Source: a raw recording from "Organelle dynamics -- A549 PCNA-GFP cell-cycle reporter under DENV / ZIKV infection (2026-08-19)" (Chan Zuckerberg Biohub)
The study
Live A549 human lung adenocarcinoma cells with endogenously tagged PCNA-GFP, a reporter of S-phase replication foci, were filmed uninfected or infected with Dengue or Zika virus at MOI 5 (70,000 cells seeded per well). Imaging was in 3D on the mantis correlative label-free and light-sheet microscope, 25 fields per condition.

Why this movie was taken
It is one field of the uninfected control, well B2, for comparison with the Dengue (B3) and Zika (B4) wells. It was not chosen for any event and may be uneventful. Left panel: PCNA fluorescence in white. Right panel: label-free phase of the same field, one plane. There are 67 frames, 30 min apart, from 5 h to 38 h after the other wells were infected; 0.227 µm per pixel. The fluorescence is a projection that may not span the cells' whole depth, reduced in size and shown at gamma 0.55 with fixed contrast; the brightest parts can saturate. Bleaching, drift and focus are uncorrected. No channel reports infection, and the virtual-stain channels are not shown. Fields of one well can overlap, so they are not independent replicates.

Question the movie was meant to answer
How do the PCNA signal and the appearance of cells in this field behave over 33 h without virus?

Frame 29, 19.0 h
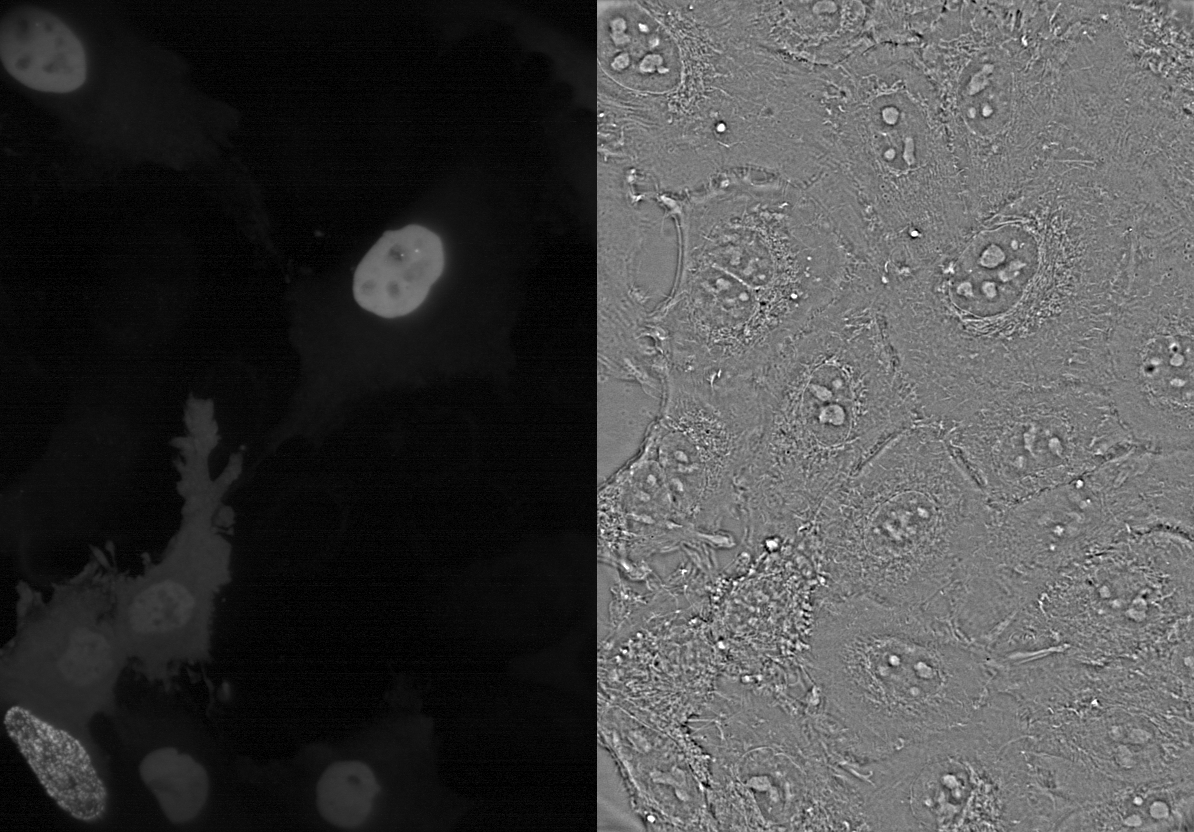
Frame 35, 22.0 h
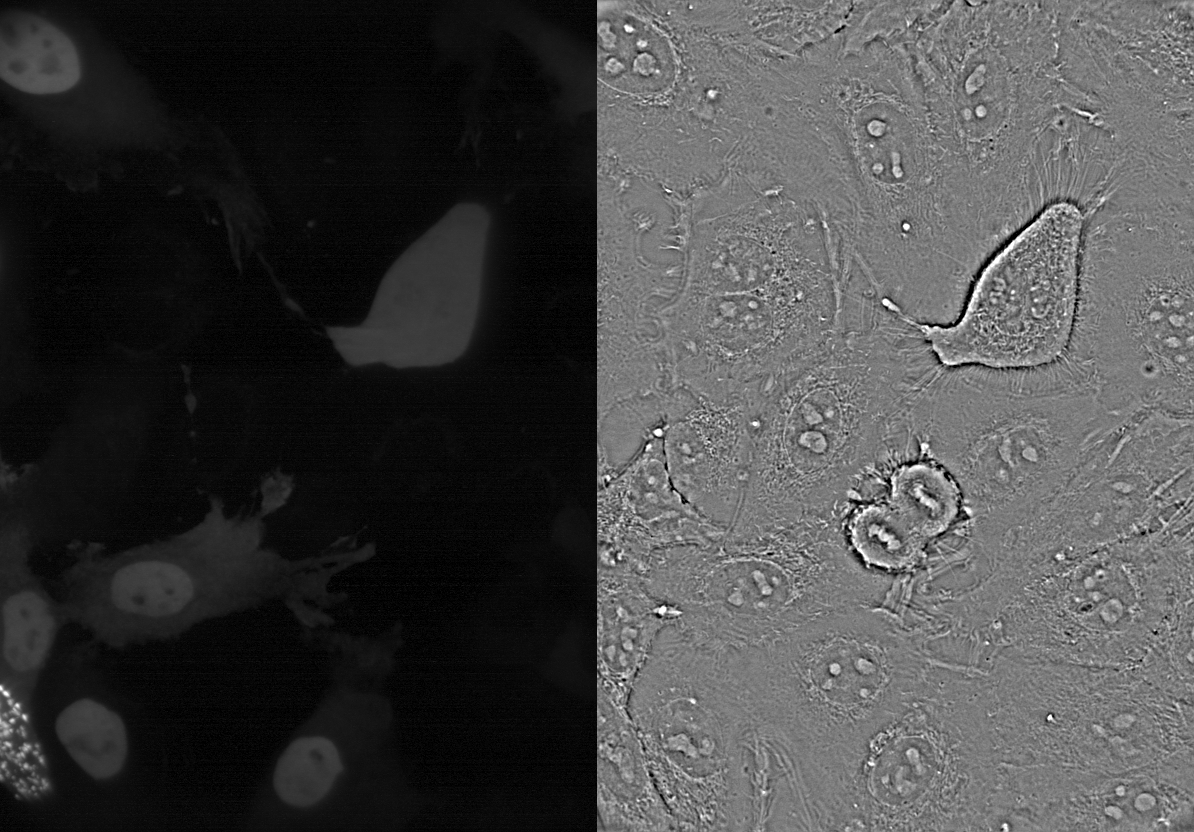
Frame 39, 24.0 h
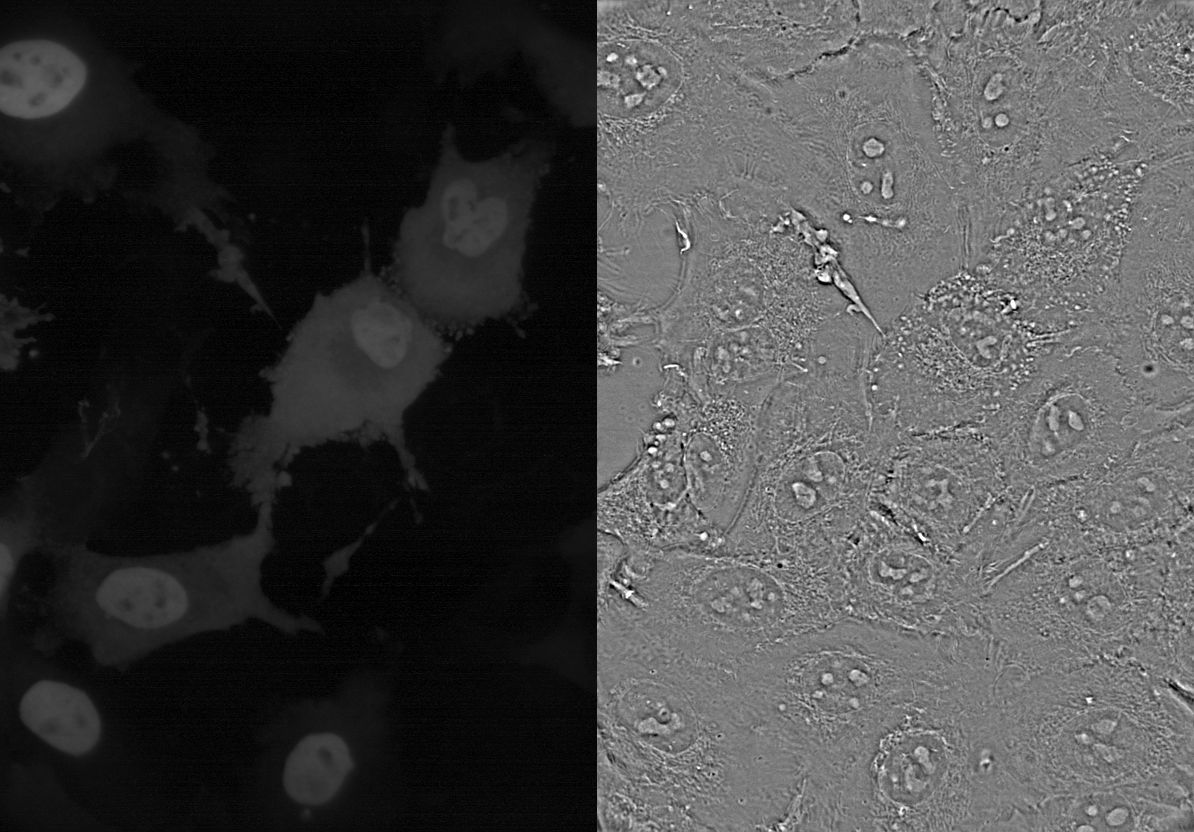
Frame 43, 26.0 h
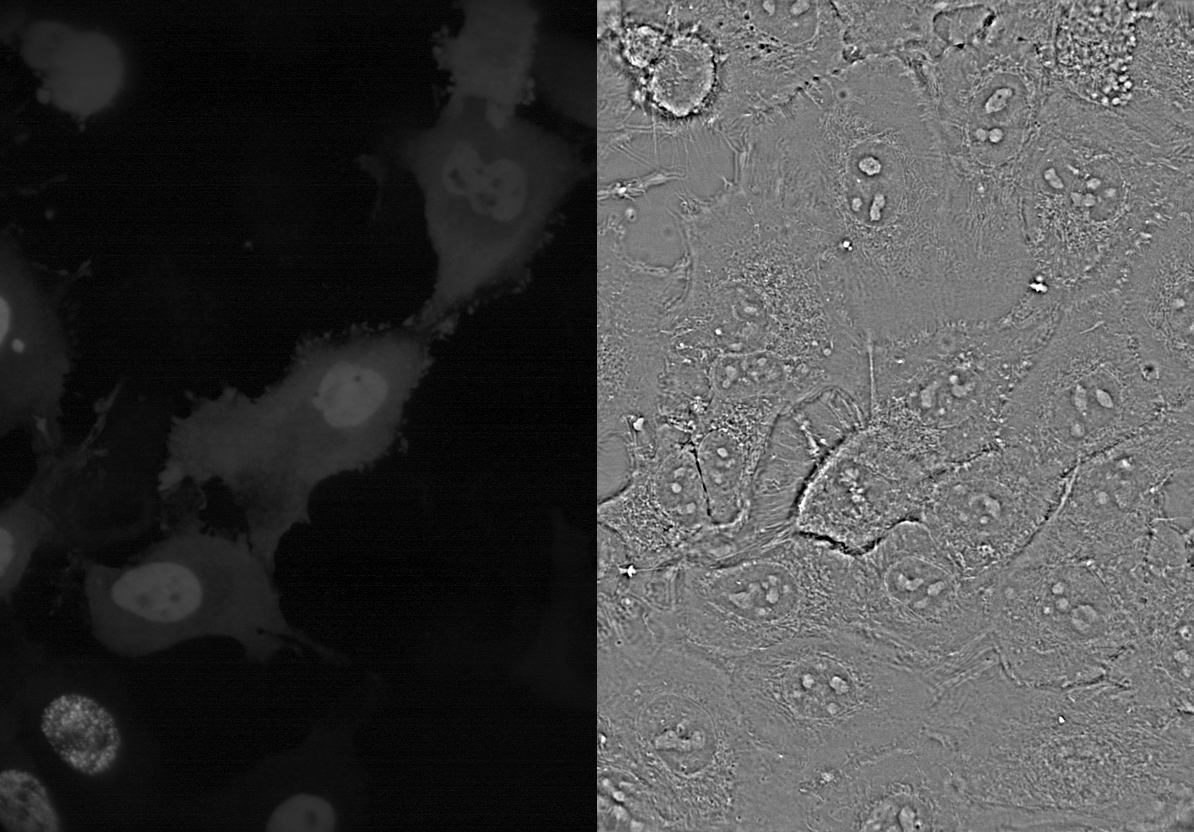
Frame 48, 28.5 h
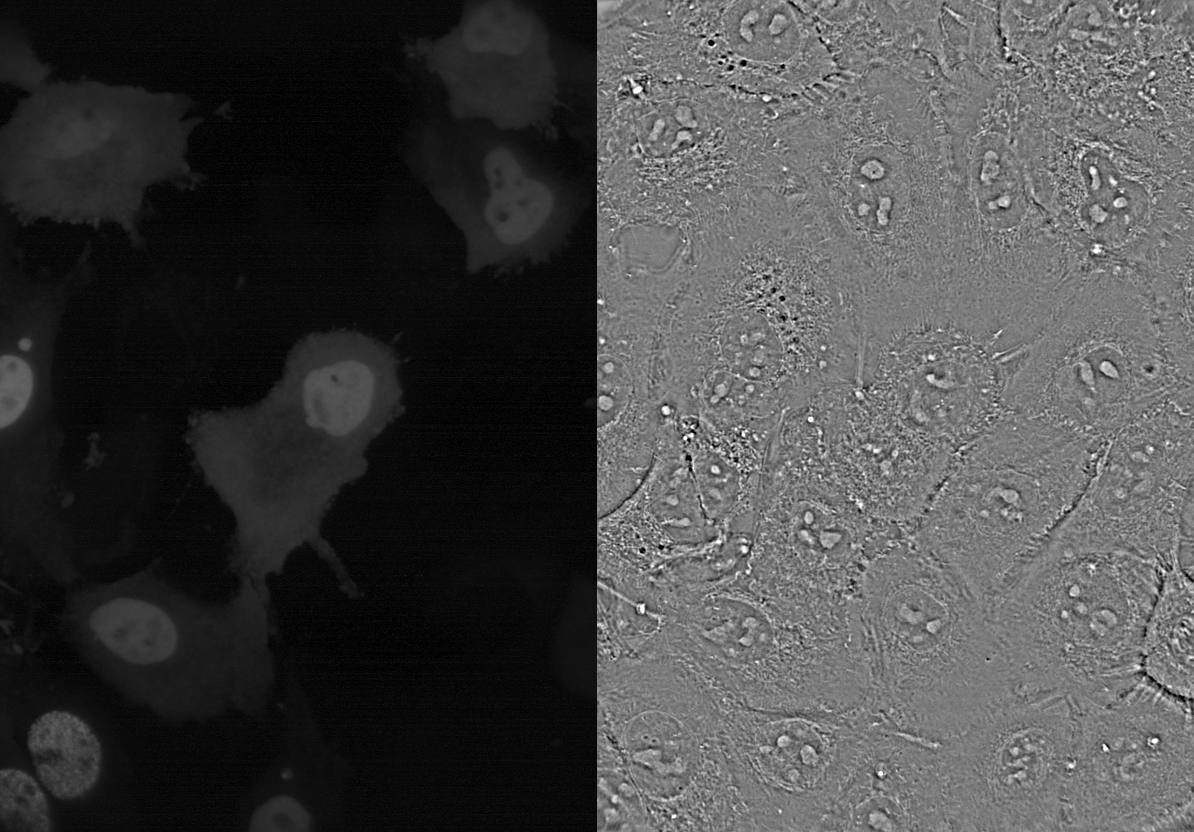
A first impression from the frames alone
Daughters that stay out of S phase keep visible cytoplasmic PCNA for many hours, while the daughter that enters S clears it earlier. The lower-left daughter (born about 18.5 h) and the central cell's lower daughter (born about 22.5 to 23 h) still show a clear PCNA-filled cytoplasm at 38.0 h and no foci. The lower-central cell's left daughter already has a nucleus standing out with little visible cytoplasm by 17 to 20 h, and it forms foci at 25.5 h. Early nuclear PCNA accumulation might therefore separate cells committed to replicate from cells pausing in a G0/G1-like state, hours before foci appear. Cell thickness, spreading, expression level and the gamma display could mimic this, and only a few daughters are comparable.

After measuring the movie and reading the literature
Visible cytoplasmic PCNA does not rule out replication
After division, newborn lung cancer cells pull the replication protein PCNA back into the nucleus at very different speeds; 3 of 13 cells that started copying DNA still had much of it outside, so slow recovery does not mean a cell has paused, though a weak tendency remains possible.

First, what could not be tested: without raw stacks, ratios cannot be corrected for cell thickness; there is no p21, CDK2 or DNA reporter; and all five control fields come from one well.

When a cell divides, PCNA spreads through it, and the daughters gather it back into their nuclei. The first reader saw two daughters that kept cytoplasmic PCNA and did not replicate, and one that cleared it early and did, and proposed that early gathering marks commitment.

The cells are mostly as described. The replicating daughter had a nuclear/cytoplasmic ratio of 8-10 within 4 h and 16 before its foci; the lower-left daughter took 19.5 h to reach 6, and the central one 15 h to reach 4.8. But the lower-left cell's cytoplasm had by then faded to nearly the early clearer's level, and the early clearer's sister also cleared without seen foci before leaving view.

As a rule it fails. Across five fields I kept 13 daughters that entered S and 10 that did not while followed. Three of the 13, all in 0085, entered with ratios of 4.3-5.7, no higher than the 'paused' cells, and their cytoplasm was visibly bright as foci appeared. Three of the 10 non-entrants had ratios of 28-40 without foci in 11-19.5 h. In one pair the slow sister replicated while the cleared one had not.

Much still leans the reader's way. Ten of 13 entrants exceeded the lower-left cell's final ratio, and 15 of 17 clean entries in a wider set were above 6. At about 4.5 h, entrants had 5.3 against 3.2 (AUC 0.70, p = 0.11; 0.74, p = 0.06 with the other ring), and a pooled risk-set test reached z = 2.0. Compared within fields this shrank to z = 0.75-0.90 (permutation p = 0.17-0.28), and the current ratio gave z near -0.3. One field supplied six entrants and no non-entrants; the main field five of ten non-entrants. So a weak tendency is neither shown nor excluded.

Seen: variable, gradual refilling, and S entry before it is complete. Inferred: that refilling is a general G1 process only loosely tied to the S decision. Mechanism is untested. Projection, thickness and ring choice could create part of the ratio differences, though not foci beside bright cytoplasm.

The record has no paper. The nearest work I opened, PMC5464964, already reports cytoplasmic spread at mitosis, low G1 PCNA, the rise toward S, and loss in quiescence. What is left is a small negative result on one proposed predictor. Checking also corrected my own first count: one cell I had called a non-entrant replicated at 17 h.

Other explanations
1. Fast early recovery weakly predicts S entry or shorter G1. For: pooled tests above; main-movie cells; pair 29/19 (faster sister entered at 13.5 h, slower at 17 h); rho with S age among entrants -0.39 and -0.52 (p = 0.19, 0.07). Against: within-field tests near null, pair 56/53 reversed, pair 65/57 not ordered by early N/C, 53/62/92. The data are too few to exclude it. About 35%, field confounding and thickness effects included.
2. Strict rule, visible cytoplasmic PCNA means no S entry: refuted by 3 of 13 entrants. Under 3%.
3. Projection, thickness and display. The partial-depth projection, ring choice, neighbour overlap and gamma could produce or mask part of any N/C difference: track 29 is 6.3 by one ring and 2.8 by the other. They cannot create foci in a cell with visibly bright cytoplasm, and C versus A differ severalfold after linearisation; but thickness versus concentration is not separable here.
4. A is losing PCNA on the way to quiescence. For: both compartments fade. Against: B does not fade; C's nucleus fell about 30% and then replicated. Cannot tell.

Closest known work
Nearest: PMC5464964 (opened), endogenous mRuby-PCNA. It reports cytoplasmic redistribution at nuclear envelope breakdown, lower PCNA in G1, a rise 8-10 h after mitosis marking S entry, and gradual loss over 48 h as an early marker of quiescence (not seen in contact-inhibited HeLa). Same: live endogenous PCNA, nuclear rise toward S, fading in arrested cells. Left as new: only the daughter-by-daughter nuclear/cytoplasmic ratio and the finding that S can start while it is low; I did not find these in the passages read.
PMC5364389 (opened, passages): mRuby-PCNA with p21/CDK2 reporters; p21 inherited from the mother decides post-mitotic arrest. Same question, different marker.
PMC2882901 (opened, passages): two G1 states by chromatin-bound Mcm6, with bound PCNA; fixed extracted cells.
PMC5069676, PMC3501000 (abstracts only): exported cytosolic PCNA in leukaemia cells and neutrophils.

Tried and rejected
Tests the claim needs: (a) N/C at matched age, run: pooled lean, null within field; (b) risk-set test handling censoring, run in this revision: same; (c) volume-corrected ratios from raw stacks, cannot be run; (d) p21/CDK2/DNA label, cannot be run; (e) independent wells, cannot be run for controls (one well).

Corrections to my first version: track 19 (0043) is not a cleared non-entrant; it split into track 32 and entered S at frame 52, age 17 h. Track 56 (born frame 25, sister of 53) was missed and is a slow entrant. Track 94 dropped: cut by the left edge when foci appear. The first sample's figures (12 vs 11 cells; AUC 0.73/0.76, p = 0.07/0.04, within-field 0.24/0.22) are replaced by 13 vs 10.

Also against my reading: first pass pooled p = 0.02, AUC 0.77, and N/C75 vs G1 length rho -0.61, with edge, polyploid and already-S cells included.

Known flaws: 56's samples at frames 31-35 (a check back-extension) probably belong to a neighbour, so its early value is unreliable; its later values are from the checked track. Track 51 points before frame 20 are segmentation errors. Births and pairs were assigned by eye. 53 is edge-cut from about frame 65. Early nuclear PCNA (AUC 0.64), cytoplasm (0.45) and nuclear area (0.48) did not separate groups.

